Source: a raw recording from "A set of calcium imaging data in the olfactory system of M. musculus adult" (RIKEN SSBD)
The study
The authors use in vivo two-photon imaging of GCaMP (variant not recorded; brighter when calcium rises) in the adult mouse olfactory system: sensory neuron cell bodies, their axon terminals in glomeruli, and mitral/tufted cells. The collection compares activity during different nasal airflows and during odors at several dilutions.

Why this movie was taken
It is one trial of many, not chosen for its content: olfactory bulb, mitral/tufted cells (dendrites in glomeruli, inferred), octylamine 1:100, periodic airflow with one artificial sniff per 0.6 s (odor, dilution and airflow inferred from labels, airflow also from the series' signals). Other trials use continuous airflow. Both panels show the same 509 x 24 µm strip, 0.66 µm per displayed pixel. Top: gray fluorescence, fixed contrast, lightly smoothed. Bottom: dF/F against the mean of 47-52 s, 4 µm blur: black no change, red +30%, yellow +80%, white +150% or more, blue -25%, cyan -50%. Each of 207 frames averages 3 scans, 0.106 s apart, covering 47.0-68.8 s of a 76 s recording. Odor onset is not recorded; about 54 s is inferred from other trials. No breathing trace, motion or bleaching correction; detector offset not subtracted.

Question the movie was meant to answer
Does fluorescence in this strip change around the odor period or with the sniff cycle, and if so where, when and in which direction?

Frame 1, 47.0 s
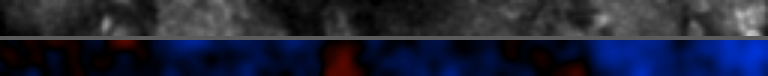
The strip crosses the glomerular layer of a mouse olfactory bulb, where each glomerulus gathers the axons of sensory neurons expressing the same odorant receptor. Those axons release glutamate onto the apical dendritic tufts of mitral and tufted cells, the likely source of the GCaMP signal here, while periglomerular and short-axon cells inhibit both sides of the synapse. Brighter GCaMP means more dendritic calcium, entering through voltage-gated channels and NMDA receptors. Sensory neurons in many preparations also respond to airflow itself, with a strength that differs between glomeruli (PMC13116878), so artificial sniffs every 0.6 s could pace the tufts before any odor arrives. The trial asks how octylamine, an amine, changes that activity: more calcium, or less through lateral inhibition or reduced drive.

The tissue is in its pre-odor state. Patches of brighter, mottled neuropil, probably glomeruli, are separated by dim gaps. The two bright territories toward one end sit clearly below their own baseline average, by about 13% and 17%, while most others lie close to theirs. Because that average spans several sniffs, these tufts may be in the calcium trough between sniffs, but one frame cannot establish a rhythm. One small mid-strip patch is up to about 10% above average; it is dim, so slight movement or noise could explain it as well as local activity.

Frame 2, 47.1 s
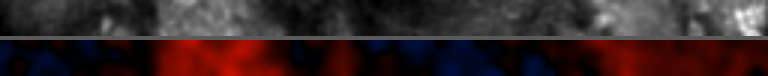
Calcium rises almost at once in the dendritic tufts of several separate glomeruli, as expected if a shared burst of sensory input has just reached them. Within about 0.1 s, the large mottled glomerulus toward the other end of the strip goes from slightly below its baseline average to about 17% above it, a little over 20% in its most active parts. The two bright territories that had been well below average rise to about 7-11% above. Their texture stays in place while the dim gaps and several neighbouring patches barely change, which favours local calcium entry over a general brightness change; the tissue slides sideways by less than 0.1 µm, although movement in depth is not excluded.

Odor is not expected yet, so airflow-evoked glutamate release from sensory axons is the probable drive. This supports the earlier trough reading, but only a repeat about 0.6 s later would tie it to the sniff. The uneven response suggests that glomeruli differ in airflow sensitivity or inhibition. The small mid-strip patch stays about as bright as before while the others rise, so it does not follow them and remains ambiguous.

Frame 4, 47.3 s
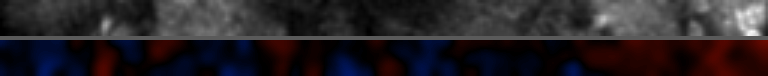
Calcium collapses first in the large mottled glomerulus and about a frame later in the two bright territories, so these tufts share a burst but run slightly out of step. The large glomerulus slips from about 17% above its baseline average to 12% after 0.1 s, then to about baseline by 47.3 s. At 47.2 s the bright territories hold at 10-11%, the outermost having gained a little, and by 47.3 s both have eased to about 5%.

The quick fall probably means that sensory glutamate release was brief, with pumps and buffers then clearing dendritic calcium; periglomerular inhibition may cut the response short. The later territories may receive later or slightly longer input, weaker inhibition or a different mix of mitral and tufted dendrites. In other studies, mitral and tufted cells lock to different parts of the sniff (PMC7378796). The steady texture and staggered decay argue against a uniform brightness change, though local movement in depth remains possible. One rise and fall suits a sniff response but does not yet show a rhythm.

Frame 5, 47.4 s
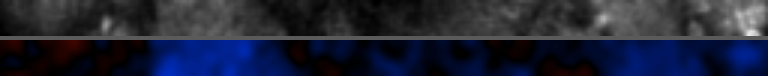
Calcium is now low in all the glomeruli that rose at 47.1 s, so the burst of tuft activity has ended, within about 0.3 s of its start. The large mottled glomerulus sinks from about its baseline average to about 13% below it. The two bright territories, still slightly elevated a frame ago, drop to about 9% below, so their longer response looks like a delay of no more than one frame (0.1 s) rather than sustained input.

Falling below average need not mean active inhibition: if sniffs keep raising calcium, the average lies above the resting level, and tufts pass beneath it whenever sensory glutamate release pauses. Periglomerular inhibition may still deepen the trough. The dim tissue beyond the large glomerulus stays near average, which argues against uniform dimming. The fall is steep for the slower GCaMP variants, so a fast variant is possible; the strip moves sideways by less than 0.1 µm, so lateral movement adds little, while a change in depth is not excluded. A new rise near 47.7 s would support sniff pacing.

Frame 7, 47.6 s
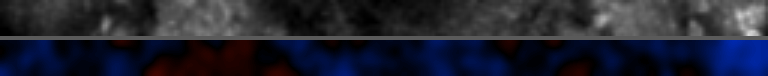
Sensory input probably reaches the tufts again, about 0.5-0.6 s after the first rise, close to the artificial sniff period. The large mottled glomerulus reaches its trough about 18% below average at 47.5 s, then climbs within one frame to about its average or slightly above. The two bright territories keep falling to about 23-24% below at 47.5 s. The inner one then returns almost to average, while the outermost recovers only to about 14% below.

The large glomerulus therefore leads both the fall and the recovery, with the outermost territory last, strengthening the idea of a delay between glomeruli. Receptor-specific airflow sensitivity, or tufted dendrites responding before mitral ones as seen elsewhere, could set this order. Airflow-driven glutamate release remains the likeliest pacemaker, though two rises are few and sniff-linked movement in depth could also repeat. The glomerular texture stays in place, and the dim gaps show no matching rebound, which favours local calcium entry.

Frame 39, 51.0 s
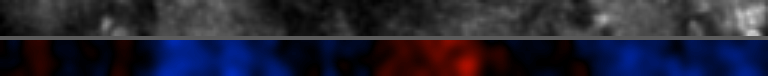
Before any expected odor, the glomerular tufts still cycle with the artificial sniffs, so airflow alone probably keeps driving them. The large mottled glomerulus leaves its trough first, reaching average by 50.6 s and about 15% above it at 50.7-50.8 s. The inner bright territory follows within a frame and the outermost later still, and all three are low again at 51.0 s. These peaks come 3.6 s after the first, or six sniff periods, and the order is unchanged, which makes sniff pacing much more likely.

A dim mid-strip territory, quiet through the earlier cycles, now joins in about 0.1 s late: it peaks at 50.9 s, about 13% above average overall and 20-30% in its core, and is still raised as the others fall. Such an occasional, late response suggests weak drive near threshold, with receptor-specific input or inhibition from active neighbours setting its timing. A smaller patch nearby brightens irregularly and without a fixed relation to the sniff, so it probably reflects noise, slight movement or unrelated local activity. The separate timings rule out uniform flicker; sideways movement with each sniff is below about 0.1 µm, too little to explain the large swings, but depth changes cannot be excluded.

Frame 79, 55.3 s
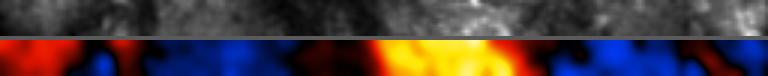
Octylamine has probably reached the nose, and its receptors now add to the airflow drive: this sniff recruits far more dendritic calcium than the earlier ones seen. After ordinary trough levels at 54.6 s, the large mottled glomerulus jumps to about 50% above average by 54.8 s and 54% at 55.0 s, some three times its airflow-only peak, and the two bright territories reach 38-45%. All three are below average again by 55.3 s, so their stronger input still ends with the sniff.

The mid-strip territory starts in the same frame, passes 110% at 55.0 s and peaks near 125% at 55.1 s, with its core at the display limit, then is still about 75% up as the others fall. Its tufts may receive prolonged odor-driven glutamate, outlasting local inhibition, though slow GCaMP decay contributes. Fine bright processes emerge within it, supporting a real glomerulus rather than movement of dim tissue. The dim tissue beyond the large glomerulus, earlier taken as a quiet reference, responds too: it rises last, to about 40% at 55.2 s, perhaps through weaker receptor affinity or early inhibition. A small bright structure beside it dims, through inhibition or slight movement: the tissue slides by about 0.2-0.3 µm with this sniff, enough to alter small edges but not whole glomeruli.

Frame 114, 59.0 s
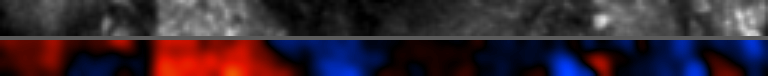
The odor response has become selective, though not smoothly. The mid-strip tufts, the strongest responders to the first odor sniff, decay to near average by 55.9 s without a clear second peak. They give a small pulse, fire again to about 40% at 57.5 s (60% in their core), and then nearly fall silent, staying about 0-10% above average through the whole latest cycle. The other glomeruli still fire strongly with each sniff. The large mottled glomerulus reaches about 60%, down from nearly 80% at 56.1 s. The inner bright territory reaches about 43% and the outermost 28%. The dim tissue beyond the large glomerulus has grown from 40% to 57%, again last.

Those peaks exceed the airflow-only ones, so octylamine is probably still present and its removal alone would not explain the loss. The mid-strip sensory neurons may be the most sensitive and so adapt, or enter depolarization block, first. Elsewhere, high-affinity glomeruli can respond less as drive rises, through inhibition within and between glomeruli (PMC11908152). The brief return at 57.5 s favours a fluctuating contribution from such inhibition over adaptation alone. The gap toward the large glomerulus has drifted to about 10-14% below average, which suits inhibition or less stray light; the gap beside the inner territory is paired with a brightened edge and a lasting shift of about 0.4 µm, so displacement explains that one better.

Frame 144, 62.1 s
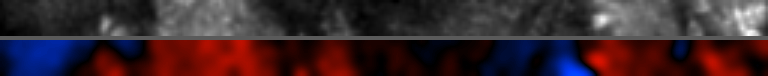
The strong odor drive has ended, perhaps because octylamine is gone, and the glomeruli do not all return to their earlier state. The last large pulses come at 60.4-60.6 s. Tufts in the two bright territories again follow each sniff: the inner one still reaches 27% at 61.0 s, then 12-17%, and both fall about 15-25% below average between sniffs, near their airflow-only swing. The large mottled glomerulus, which peaked near 60% around 59 s, first drops to about 12% below average at 60.7 s and hardly answers the next sniff. Only from 61.5 s does it climb to a plateau about 11-19% up with little sniff rhythm. Because calcium had already cleared, this looks like a delayed rebound rather than leftover odor calcium; release from inhibition, or tonic firing of sensory axons after the odor, could drive it.

The dim tissue beyond it has switched from the strong late response to about 10% below average throughout the cycle, suggesting after-inhibition or exhausted sensory input. The mid-strip tufts are almost silent, within about 5% of average.

The small bright structure that dimmed earlier has brightened, and from about 61.3 s it pulses in the bright territories' troughs, reaching 20-30%. The tissue near the bright territories remains shifted by about 0.4 µm, which could affect its steady level, but a new pulse at sniff rate points to local calcium.

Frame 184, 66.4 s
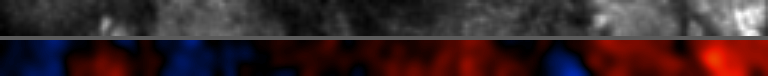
The tufts are now in a post-odor state that differs by glomerulus, so losing the odor drive has not simply restored the airflow rhythm. The large mottled glomerulus has slowly lost its plateau, reaching average by about 65.5 s and now staying near or just below it through a whole sniff, without its former swing. Adapted receptors, depleted sensory terminals or lingering presynaptic inhibition could mute its airflow response; in another habituation study the sensory neurons adapted while their terminals could still release (PMC4585128). Lost airflow is unlikely, because the two bright territories still cycle: the inner one swings between about +13% and -20%, while the outermost regains about 20%.

The dim tissue beyond the large glomerulus has largely recovered, from about 10% below average to only 2-5% below. Mid-strip tufts are waking again: they give late pulses of about 15% at 63.4 s and 18% at 64.0 s, weaken, and now climb from 6% at 66.3 s through 9% at 66.4 s, rising with or just after the inner bright territory.

The small bright structure has pulsed with every sniff in the bright territories' trough, its peaks growing from 20-30% to about 40-50%, without a matching loss beside it. Its size, about 6 by 10 µm, suits a small cell body or a dendrite bundle. The growth favours a local calcium rhythm that follows the odor, though movement in depth remains possible.

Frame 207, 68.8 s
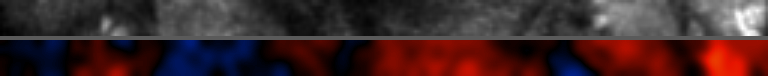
The mid-strip tufts have regained a sniff response, so their earlier near-silence was probably reversible adaptation or inhibition. Their pulses grow over the last sniffs, from about 20% above average at 66.9 s to 24% at 67.6 s and 27% at 68.3 s (40% in the most active parts), then ease to about 6%. That is roughly twice their pre-odor peak. They peak with the inner bright territory or up to one frame after it, so their timing is a short delay rather than opposition.

Airflow still drives the bright territories. The inner one drops to about -21% at 68.5 s, is near average 0.1 s later and reaches about +16% by 68.7-68.8 s. The fast upstroke suits renewed glutamate release.

The large mottled glomerulus stays between average and about 8% below it. Its sniff response remains muted to a few percent. Bleaching is a poor explanation, since quiet gaps have not dimmed.

The small bright structure again peaks in the bright territories' trough, at about 65-70%. The repeat shows sniff locking in near-opposition to its neighbours. The structure slides sideways by less than 0.1 µm with each sniff while its own brightness swings widely, so differently timed calcium is the better reading; movement in depth is the remaining alternative.

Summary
Odorant receptors on sensory neurons sort smells by glomerulus. There, sensory axons release glutamate onto mitral/tufted dendrites, the likely GCaMP source here, and local interneurons restrain both. From 47 to about 54.7 s, airflow probably drove the tufts: the large mottled glomerulus and two bright territories rose and fell by about 15-20% with the 0.6 s sniffs, the large one first by about 0.04-0.07 s. A mid-strip territory joined only occasionally, slightly late.

From about 54.8 s, probably when octylamine arrived, each sniff raised more calcium. Mid-strip tufts reached about 125% at 55.1 s, fell to near average by 55.9 s, returned to 40% at 57.5 s and were nearly silent by 59.0 s. The large glomerulus peaked near 80% at 56.1 s and slipped to 50-60%. The dim tissue beyond it, with no clear response before, gave ten sniff-spaced pulses, growing from about 40% to 60-65%.

These stopped abruptly near 60.8 s, and that tissue fell about 10% below baseline until about 62.2 s, then mostly recovered. The large glomerulus dropped below average, rebounded to a plateau of 11-19% from 61.5 s, then sank to average with its rhythm muted. The bright territories kept cycling, a small bright structure began pulsing in their troughs, and mid-strip tufts recovered in steps from 63.4 s.

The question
Yes, fluorescence changes with the sniff cycle and around the inferred odor period. Sniff cycling precedes odor (47.0-54.7 s) in the large glomerulus and bright territories. In two continuous-airflow trials of nearly the same strip it is almost absent (about 0-2% against 16-19%), so the pulsed air causes it. From about 54.8 to 60.8 s, these glomeruli and the dim end tissue show larger increases with each sniff, while mid-strip responds mainly to the first. In the continuous-airflow trials the large glomerulus and dim tissue still pulse, so the odor itself may be pulsed, but the bright territories fall below baseline, the inner one by about 20%. Their increase here therefore depends on pulsed airflow. Afterwards, the dim end tissue decreases and the large glomerulus rebounds. The movie answers where, when and in which direction clearly, but the cause only partly: odor timing is inferred, there is no blank, and a tissue shift of about 0.4 µm starts with the odor and alters small edges. Quiet gaps show no bleaching.

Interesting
1. Opposite adaptation: mid-strip responses collapse while the dim end tissue's pulses grow. High-affinity receptors may adapt or enter depolarization block while weaker input builds up or inhibition relaxes. The mid-strip collapse repeats in another pulsed-airflow trial, but there the dim tissue starts near 60% and hardly grows; with continuous airflow mid-strip keeps firing again. I am confident of the collapse under pulsed air, not of its cause. Test a dilution series while imaging sensory terminals and tufts together.

2. Divergent aftereffects: when the dim tissue's pulses stop, it drops below baseline while the large glomerulus rebounds after a delay, then stays muted. The dim tissue's drop appears in all four trials. The rebound appears in both continuous-airflow trials but not in the other pulsed one, where the rhythm is still muted. Release from interneuron inhibition or altered sensory firing could explain this. I am fairly confident of the suppression and muting. Repeat with blank trials and a photoionization detector, then block GABA receptors.

3. Glomerulus-specific sniff phase: mid-strip tufts peak about 0.05-0.1 s after the inner bright territory, but a small bright structure pulses in near-opposition, starting only after the odor and growing to 65-70%. It does so in both pulsed-airflow trials and not with continuous air. Sideways movement is too small to explain it, so inhibition-timed or rebound calcium is likely; depth movement is not excluded. Vary sniff frequency, add a calcium-insensitive reference dye and compare glutamate-sensor timing.

